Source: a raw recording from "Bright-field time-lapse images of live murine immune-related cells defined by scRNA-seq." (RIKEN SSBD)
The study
The depositors filmed single live mouse cells, isolated each with an automated cell picker, and profiled it by single-cell RNA sequencing to assign its type. One set covers three cell lines (T cell, leukemia, hematopoietic progenitor), apparently imaged as a mixture (inferred from the file name); another covers primary blood CD4+ T, CD8+ T and B cells.

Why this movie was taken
It is one of many recordings pairing a live cell's appearance with its sequenced type, and was not chosen for any event. This cell was assigned to the hematopoietic progenitor line. Greyscale transmitted light, Nikon Ti2-E, 20x objective, one focal plane, no fluorescent marker; brightness is optical contrast and depends on focus. 30 frames, 1 min apart, 0 to 29 min. The field is a 32 x 32 µm crop, enlarged 4x to 0.08 µm per pixel, so fine detail is limited. The crop appears to be re-centred on the cell in each frame (inferred), so travel cannot be measured. No treatment, stimulus or control is recorded; medium, temperature and substrate are unknown.

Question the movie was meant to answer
What do the outline, surface and internal texture of a live cell of this type look like, and do they change over 29 min?

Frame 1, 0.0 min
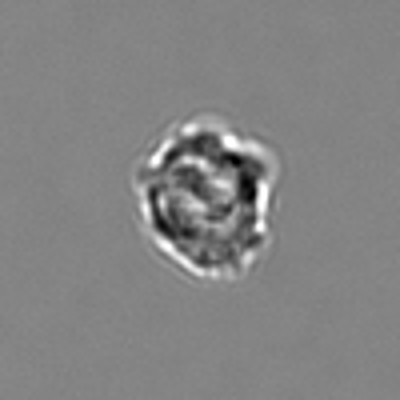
A hematopoietic progenitor is a non-adherent, dividing blood precursor: a large nucleus fills much of the cell, and a thin layer of cytoplasm holds mitochondria, vesicles and the centrosome. In such cells generally, a cortex of actin and myosin II beneath the membrane sets the shape. Where the cortex contracts or detaches, cytoplasmic pressure can push out a bleb, which grows within tens of seconds (PMC9337749); where actin polymerises against the membrane, it makes ruffles or small protrusions. The movie asks how much the outline and interior of one unlabelled cell of this sequenced type, with no recorded stimulus, vary over 29 min, so one-minute sampling will catch shape states rather than every protrusion cycle.

At the start the cell is about 11 by 13 µm and already uneven at its surface. Its cortex bulges in low lobes on several sides, with a small projection on one flank, while another stretch stays smooth and nearly straight, so tension or protrusive activity probably differs around the perimeter. Curved bands inside, enclosed by a denser periphery, may be the edge and folds of an indented nucleus, but organelles or focus could produce them too. The continuous boundary and structured interior suggest an intact cell; one frame cannot show whether the lobes are moving.

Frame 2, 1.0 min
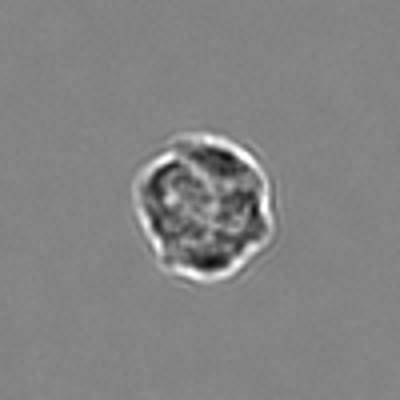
The progenitor has remodelled much of its surface within a minute, so the lobes at the start were short-lived protrusions rather than fixed shape. The two lobes at one end and the small flank projection are gone, and the cell has shortened from about 13 to 12 µm at nearly unchanged width, becoming rounder. Retraction of this kind probably reflects actin and myosin II rebuilding a contractile cortex beneath bulged membrane, though ruffles folding back would look similar. The cortex is not uniformly taut: one low lobe persists on a flank, and a small corner now protrudes at the end of the formerly straight stretch.

Inside, the broad curved bands have given way to finer mottling and a thin line running inward from a notch in the rim, perhaps a membrane fold or the edge of an overlapping lobe. This weakens the reading of those bands as stable nuclear folds, although a loosely attached cell could have rolled, or focus shifted, giving a different view of the same nucleus.

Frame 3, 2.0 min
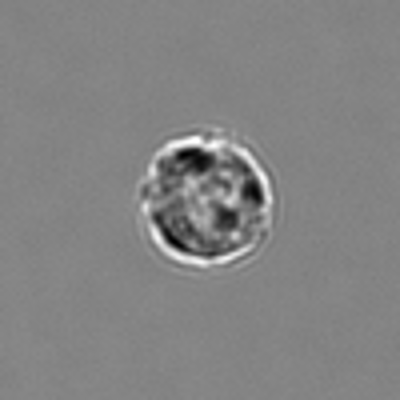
The progenitor keeps drawing in its surface and is now nearly round, about 10.5 by 11 µm against roughly 11 by 12 µm a minute ago. The flank lobe and the corner have gone, and one long side now follows a smooth arc, as expected if a contractile cortex is tightening around the cell. Its outline encloses about an eighth less area; rather than losing that much volume, the cell has probably become taller as its lobes withdrew, although a focus shift or roll could also narrow the profile.

Protrusion has not stopped. Small, faint bumps about 1 µm across sit outside the rim at three separate places, possibly small blebs or ruffle tips, so activity now takes the form of small local projections instead of broad lobes. The inward line from the notch is no longer visible, which fits a transient surface fold. Dense patches now lie beneath the rim and one lies deeper; they could be organelles, nuclear material or overlapping surface relief.

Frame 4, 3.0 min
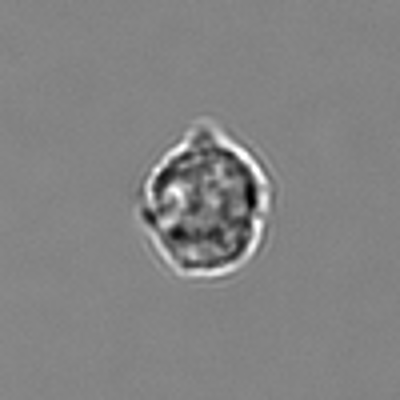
The progenitor has reversed its rounding and is pushing out again, so the near-round state was brief and not the start of lasting compaction. It now measures about 12.5 by 10 µm, mainly because a tapered protrusion, roughly 2 µm tall, has formed at one end, close to where a faint bump sat a minute ago. The tapering favours actin polymerisation, or membrane held at an attachment point, over a pressure-driven bleb, which is typically domed. The dense border of the cell body passes beneath its base, so it probably contains cytoplasm and not nucleus.

A small, dense projection now stands about 2 µm along the rim from an earlier flank bump, so it is either that bump displaced or a new one; the third bump has gone. Beyond this projection, the formerly curved side runs nearly straight to a new corner, suggesting that cortical tension has been redistributed. Inside, a hooked band lies beside the flank projection and dense material crosses the cell near the opposite end; fold, organelles and nuclear edge all remain possible, and a roll could contribute.

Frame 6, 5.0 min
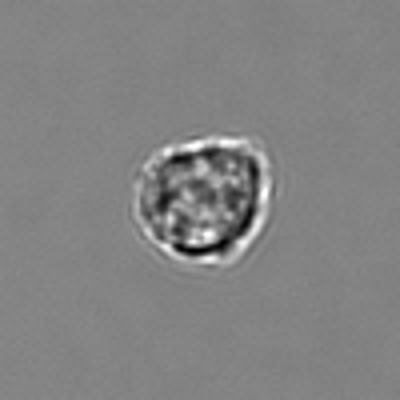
The progenitor has gone through another round of protrusion and withdrawal, returning to a compact shape of about 11 by 10.5 µm. Its tapered protrusion first widened into a low dome, while a small tip appeared at the opposite end and a lobe swelled on one flank. A minute later all three had gone, unless the cell rolled and turned them out of profile. The widening weakens my suggestion that membrane was held at an attachment point; actin-driven remodelling followed by cortical contraction fits better, though pressure could have helped fill the dome.

The cell is still asymmetric. A paler zone up to 2 µm wide separates the rim from a dense inner border on one flank, and is probably a shallow lobe of cytoplasm, while a dense crescent hugs the rim opposite. This could reflect an off-centre nucleus, but focus or edge relief could also darken that side. Two blunt corners show that the cortex is not evenly rounded.

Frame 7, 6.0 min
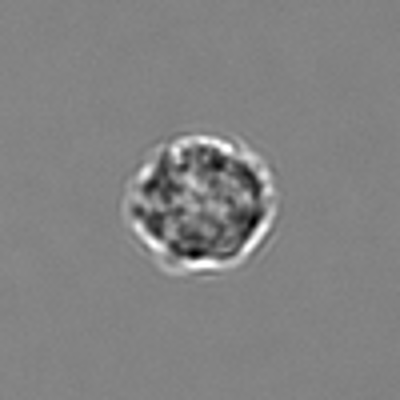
The progenitor is pushing out again, this time through several low lobes around its perimeter instead of one dominant protrusion. It has widened to about 12 by 11 µm and its outline encloses roughly an eighth more area, probably because it has flattened as the lobes spread, although a roll or focus change could contribute. A broad dome now ends at a sharp notch, and small, faint bulges stand outside the rim beyond the dome's other end and on the opposite side. Nearly straight stretches separate some of these bulges, as expected if taut cortex alternates with places where it has weakened or where actin is pushing the membrane outward.

Inside, the dense crescent has broken into patches within a minute, which weakens my suggestion that it marked an off-centre nucleus; edge relief or focus now seems likelier. Dense spots lie close to the rim on the formerly pale flank, perhaps organelles that moved into that shallow lobe, or folds of its surface.

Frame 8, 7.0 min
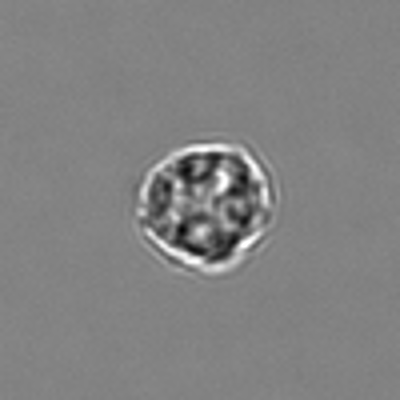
The progenitor has contracted again, its third compact state after those at 2 and 5 min, which supports repeated protrusion and withdrawal and not a one-way change. The notched dome and most of the faint bulges have been replaced by a smooth arc along one side. The cell now measures about 11 by 10.5 µm, enclosing roughly a seventh less area. Actin and myosin II have probably re-formed a taut cortex beneath the lobes, making the cell taller as it narrows. Relaxation is still local: one shallow lobe swells between two tauter, nearly straight stretches, and a small bump interrupts a flank.

The fine mottling inside has become coarse, with several dense, partly ring-shaped patches 2–3 µm across around paler centres. These could be lobes or ruffles now seen face-on over the cell body, vesicles, or folds of the nucleus. Reorganisation within one minute favours surface relief, but greater cell height or a focus shift could also strengthen this contrast.

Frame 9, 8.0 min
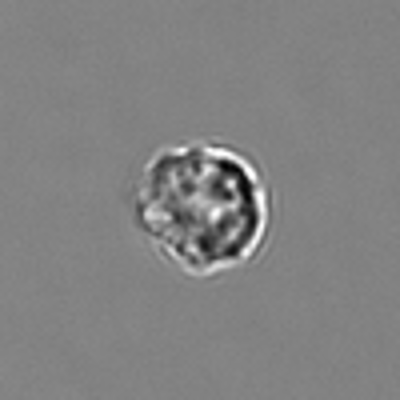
The progenitor has stayed compact, at about 11 by 10 µm, but its surface activity has become one-sided. One half of the perimeter has rounded into a nearly unbroken arc, replacing the straight stretches, corner and small flank bump seen there a minute ago. The other half has become scalloped, with low lobes and shallow notches around a straighter flank. Cortical tension is probably now more even along the smooth half, while the other half has weaker cortex or local actin-driven ruffling. Remodelling therefore does not require the whole cell to spread or contract.

The coarse, ring-like patches have broken up within a minute, which makes stable nuclear folds or large vesicles less likely than surface relief or focus. A dense crescent again lines the smooth side, opposite the lobes, as at 5 min. It could mark a thicker, steeper side of the cell facing thinner lobes, or an off-centre nucleus; a roll or tilt could also produce this asymmetry.

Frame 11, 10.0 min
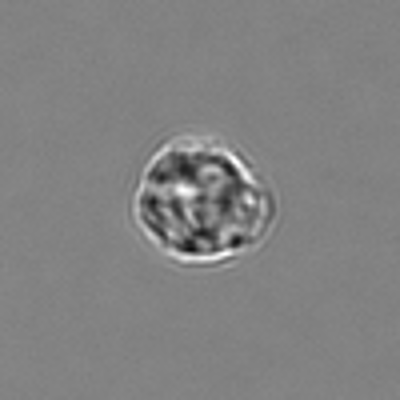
The progenitor has reversed its surface asymmetry: the flank that was smooth and apparently taut now carries the main protrusion, while the formerly scalloped half has drawn into a mostly smooth arc. The change took two steps. At 9 min the scalloped side had merged into fewer, broader lobes and a blunt corner interrupted the smooth side; a minute later a pale dome about 5 µm wide and 2 µm tall occupied that side, with a second, lower cap nearby. The cortex has therefore probably weakened, or actin has pushed outward, at new sites as contraction flattened the old lobes. A roll could mimic this reversal. At about 11 by 10 µm, the cell has not spread much overall.

The dense crescent shortened and then disappeared where the dome formed, so it was probably the steep edge of a thicker region, although a displaced nucleus is not excluded. Narrow streaks and a small ring now cross the interior; surface folds or organelles could produce either.

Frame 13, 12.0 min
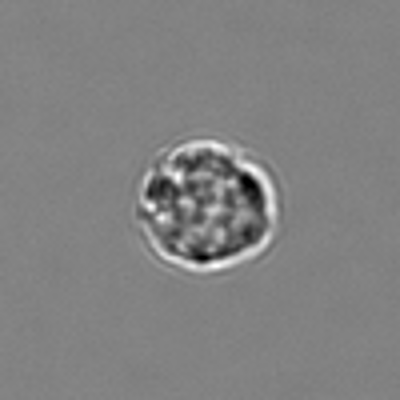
The progenitor has absorbed its main dome into a rounder body and shifted its surface activity to neighbouring cortex. By 11 min the pale dome had merged into a broad arc with a notch at one end. The dome's tip moved in by only about 0.3 µm while the shoulders beside it moved out by about 0.4 µm, and the outline enclosed almost a tenth more area. Cytoplasm has therefore probably filled out the shoulders as the cortex re-formed, and simple withdrawal is less likely. The dense crescent returned along this arc, strengthening the reading that it marks a thick, steep edge, though roll or focus remains possible.

Meanwhile, the low cap broke into a ragged cluster of projections about 1 µm across, probably ruffles or small blebs. A minute later a smooth, notch-bounded lobe about 5 µm wide occupied that site, while a second lobe and a tiny projection appeared on the adjoining flank. The opposite notch has flattened out. Local protrusion thus continued from 11 to 12 min at nearly constant overall size, about 11.5 by 10.5 µm. The streaks and ring inside have given way to mottling, which argues against stable organelles.

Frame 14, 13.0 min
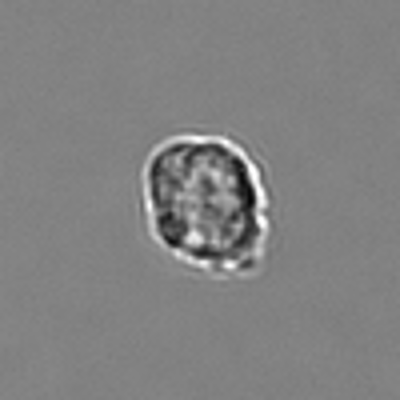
The progenitor has switched its active side again, and its surface activity is now gathered at one end, giving it a polarised shape. The notch-bounded lobes and tiny projection have been smoothed into an almost continuous rim. On the opposite side, which was a smooth arc a minute ago, a ragged protrusion about 2 µm tall has formed, stretching the cell to about 13 by 10 µm. Its edge is broken into small bumps, with a notch alongside, so it is probably a cluster of ruffles or small blebs rather than one pressure-filled dome. The cortex opposite has probably regained tension. In other leukocytes such polarity can precede crawling, but re-centring hides any travel, and rotation of the cell could have carried the lobed side round.

The dense border of the cell body again passes beneath the protrusion, as at 3 min, suggesting thin cytoplasm beyond it. That border now follows most of the perimeter, which fits a thick, steep-sided body better than a displaced nucleus, though focus could also strengthen it.

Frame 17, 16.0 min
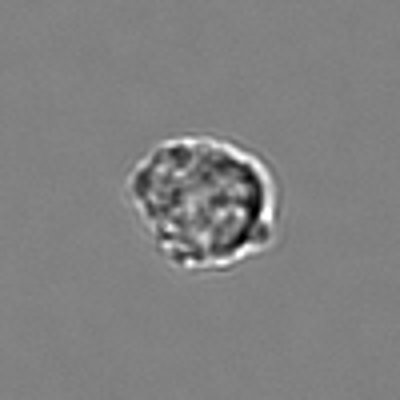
The progenitor has lost the polarity it showed at 13 min, so that ragged end was a passing burst and not a lasting front; this weakens the suggestion of preparation for crawling. By 14 min that end was smooth, and the cell was an elongated oval of about 12 by 9.5 µm, with small bumps at both ends of a nearly straight flank. A minute later its outline spread by at least a tenth: a notch-bounded dome and a neighbouring lobe about 3 µm wide had swelled from one region while the opposite cortex was drawn into a smooth arc. Both have since flattened into a low shoulder and a blunt corner, probably as contractile cortex re-formed beneath them. Activity now lies in a ragged cluster on the adjoining flank and a separate nub about 1.5 µm across, near the earlier polarised end.

One flank has stayed comparatively smooth since 14 min, so cortical tension may last longer there, unless rolling alters the view. Its dense crescent, patchy a minute ago, now continues beneath the nub, supporting a steep cell-body edge with thinner cytoplasm beyond.

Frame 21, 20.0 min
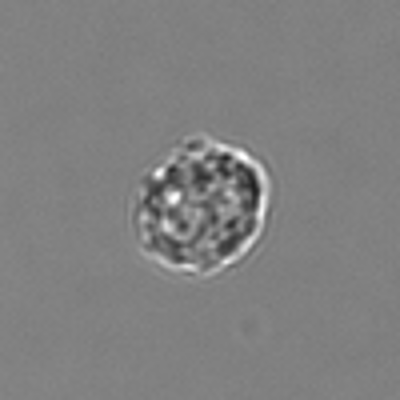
The progenitor has gone through another cycle of smoothing, renewed protrusion and contraction, with no lasting front. By 17 min its nub had given way to a low, pale lobe about 1 µm deep on the crescent flank, while small lobes crowded the opposite side. A minute later nearly all were gone, leaving a polygon of short, straight sides and blunt corners, probably a taut cortex that contracts unevenly. Its interior mottling softened at the same time, as expected if much of that texture is surface relief, although a focus shift could also soften it.

At 19 min a pale cap and a broad shoulder flanked a deep notch, stretching the cell to about 12 by 10.5 µm. Both have since drawn in by about half a micrometre and the notch has become shallower. The outline now encloses about an eighth less, a compact state again, with only a small projection at the cap and a ragged side opposite the crescent. The shoulder arose on the flank I thought held its tension longer. Because the interior texture kept nearly the same orientation from 18 to 19 min, turning in the focal plane is an unlikely explanation, so that suggestion now looks wrong.

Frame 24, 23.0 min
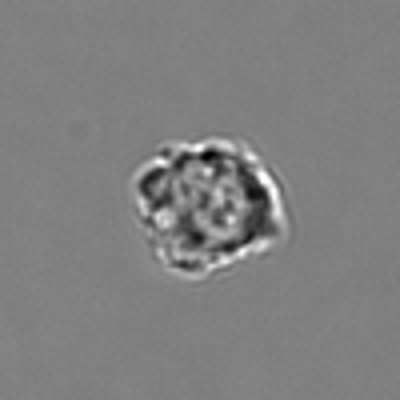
The progenitor has spread and smoothed its surface, then broken into protrusions again, this time with a sharp corner as well as lobes. By 21 min its outline had grown by about an eighth into a tapered shape about 12 by 10.5 µm, with straight flanks meeting at a point opposite a broad cap. A minute later both ends had rounded into an oval with an almost continuous rim, probably as contractile cortex re-formed, though a roll could help hide them.

Now a notch-bounded lobe about 3 µm wide and smaller bumps crowd the side that was ragged at 20 min, so protrusive activity can return to a region after a pause. Two taut flanks meet at the corner opposite. Dense material reaches into that corner instead of stopping at its base, so it is probably thick cell body pulled to a point, unlike the thinner protrusions at 3 and 13 min. The paler, mottled centre inside a dense border could be nucleus, but thickness or focus could also produce it.

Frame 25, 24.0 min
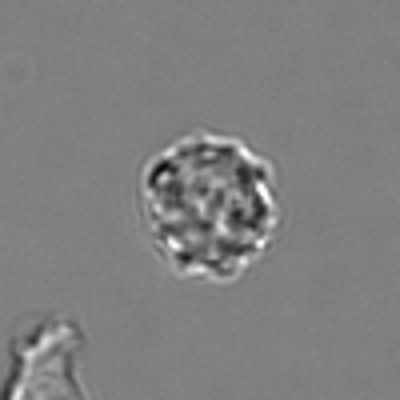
The progenitor has relaxed its sharp corner and spread its surface activity around the perimeter, so the two-sided shape of a minute ago did not last. It is now rounder, about 10.5 by 12 µm, probably because the cortex let go of the thick material drawn into that point, which has moved in by about 1 µm. The notch-bounded lobe has merged into a smoother arc, while a small shoulder stands about 5 µm along the rim from the former corner and two low, scalloped lobes occupy the end on the corner's other side. A roll could also hide the corner. The paler centre inside a dense border has given way to mottling throughout, weakening its reading as nucleus.

A second cell has entered the field for the first time, showing one ragged, tapered end about 9 µm from the progenitor and not touching it. To appear within a minute, that end must have shifted or extended at least 6 µm relative to the progenitor. Crawling or drift of either cell could explain this; re-centring hides which moved. The neighbour's type is unknown.

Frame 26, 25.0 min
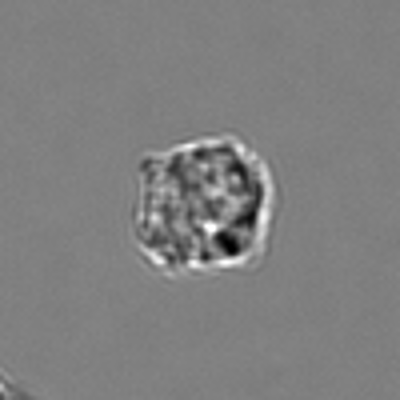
The progenitor has smoothed most of its scalloped surface into a blunt polygon of about 12 by 10.5 µm, another angular state like that at 18 min. Its outlined area has hardly changed, so this is rearrangement of the surface and not a general contraction. The two low lobes at one end have been replaced by a nearly straight edge, and the shoulder by a long smooth flank, probably as contractile cortex re-formed beneath them. Activity now lies on the opposite flank, where a broad region about 3 µm wide ends in a straight, weakly contrasted edge with a small projecting corner. Its fine texture and faint rim suggest a thinner sheet of cytoplasm, perhaps spread by actin, though tilt or focus could soften that edge.

A dense patch about 1.5 µm across now sits beside a compact bright spot inside the opposite rim; a vesicle, fold or relief could produce the pair.

The neighbour has almost left the field, its nearest visible part now about 15 µm away. Its approach was brief, without visible contact; retraction, crawling or drift could explain the separation.

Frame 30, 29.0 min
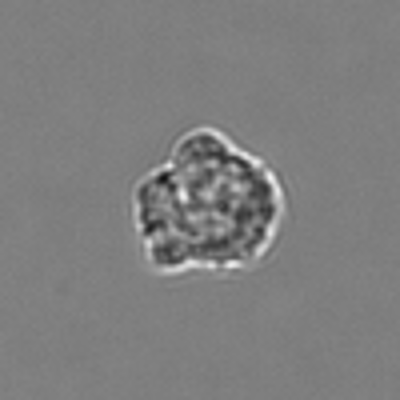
The progenitor has run one more cycle of contraction and protrusion, its strongest, ending as lobed as it began. The thin flank region was gone by 26 min, leaving an angular body with a small tip. A minute later the cell was nearly round, about 10–11 µm across with faint bumps on one flank, and its outline enclosed about a sixth less, probably under a taut cortex. By 28 min it had spread by about a quarter, to about 12.5 by 11.5 µm, with a low dome and a small lobe. The interior contrast fell in that minute, as expected for a flatter cell, though a focus shift could do the same.

Overall size then held steady while the dome became more distinct, about 4 µm wide and 2 µm tall: its tip advanced about 0.4 µm and the rim beside it drew in about 0.6 µm. The small lobe hardly advanced, and a corner on the far flank smoothed into an arc. The dome's smooth outline favours pressure behind weakened cortex, though actin could also drive it.

The bright spot was gone by 26 min and the dense patch became a rim crescent, making a vesicle unlikely. A curved inner border now beside the lobes could be nucleus or thick cell body. Over 29 min, the cell stays intact, fluctuating between compact and lobed shapes without a lasting front.

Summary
A hematopoietic progenitor's shape reflects the balance between a contractile actin–myosin cortex and forces pushing the membrane outward: cytoplasmic pressure or actin polymerisation. That mechanism is known from other cells; this unlabelled movie shows only its probable result. The cell began lobed, about 11 by 13 µm, then rounded to about 10.5 by 11 µm by 2 min. It extended a tapered protrusion at 3 min, compacted by 5 min, spread at 6 min and compacted again at 7 min. Activity then moved around the perimeter: scalloped on one half at 8 min, domed on the opposite half at 10 min, ragged at one end at 13 min. It spread with new lobes at 15 and 19 min and contracted at 20 min. Smooth or angular states (18, 22, 25 min) alternated with lobed ones, and a sharp corner appeared only at 23 min. A neighbour appeared nearby at 24 min without visible contact. The strongest cycle came last: near-round at 27 min, spread at 28 min. At 29 min the progenitor was still intact, with a broad dome and no lasting front.

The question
The movie answers this partly. The outline clearly changes: this live progenitor is roughly 10–13 µm across and alternates between near-round or polygonal shapes (2, 7, 18, 25, 27 min) and lobed ones (0, 13, 23, 29 min), usually within one or two minutes. Its surface carries domes, ragged clusters, small bumps and occasional corners beside smooth, apparently taut stretches. The interior is mottled, with changing bands, patches and rim crescents (0, 5, 10, 20 min), but nucleus, organelles, surface relief, rolling and focus cannot be separated. Two other recorded cells of this line are larger (about 14 and 15 µm mean diameter against 11 µm) and also remodel, one with protrusions several micrometres long and one staying rounder. A recorded T cell also has a rough, bumpy rim. These few cells cannot show which features are typical of the line.

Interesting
1. The progenitor compacts and spreads repeatedly. Its outlined area usually changes by about 5% per minute, but by 10–15% in the early cycles (1–2, 5–7 min) and by a sixth down and a quarter up at 26–28 min. The largest one-minute steps in the two other progenitors were about 12–15%. Contractility may fluctuate while volume stays constant. I am confident of the shape changes, less of the cause; focus could contribute. Faster three-dimensional imaging with myosin inhibition would test it.

2. Protrusions differ in form: a tapered one (3 min), a ragged cluster (13 min), smooth domes (10, 29 min) and a corner containing dense material (23 min). The cell may use both actin-driven ruffles and pressure-driven blebs, but form does not necessarily reveal mechanism (PMC9337749). Confidence is moderate for distinct forms, low for mechanisms. Membrane and actin reporters could test this: a new bleb should initially lack cortical actin, whereas a ruffle should be actin-rich from the start.

3. The active side relocates, most clearly between 8, 10 and 13 min, yet sometimes recurs (20, 23 min). Without a recorded stimulus, the cell may lack stable polarity, or it may roll. Successive frames show no steady turning in the focal plane, and texture kept its orientation as new lobes formed at 18–19 min, but most minutes change too much to exclude rolling. Confidence is low. Tracking a surface bead and labelled nucleus would reveal rotation; a chemokine gradient would test whether a front can stabilise.

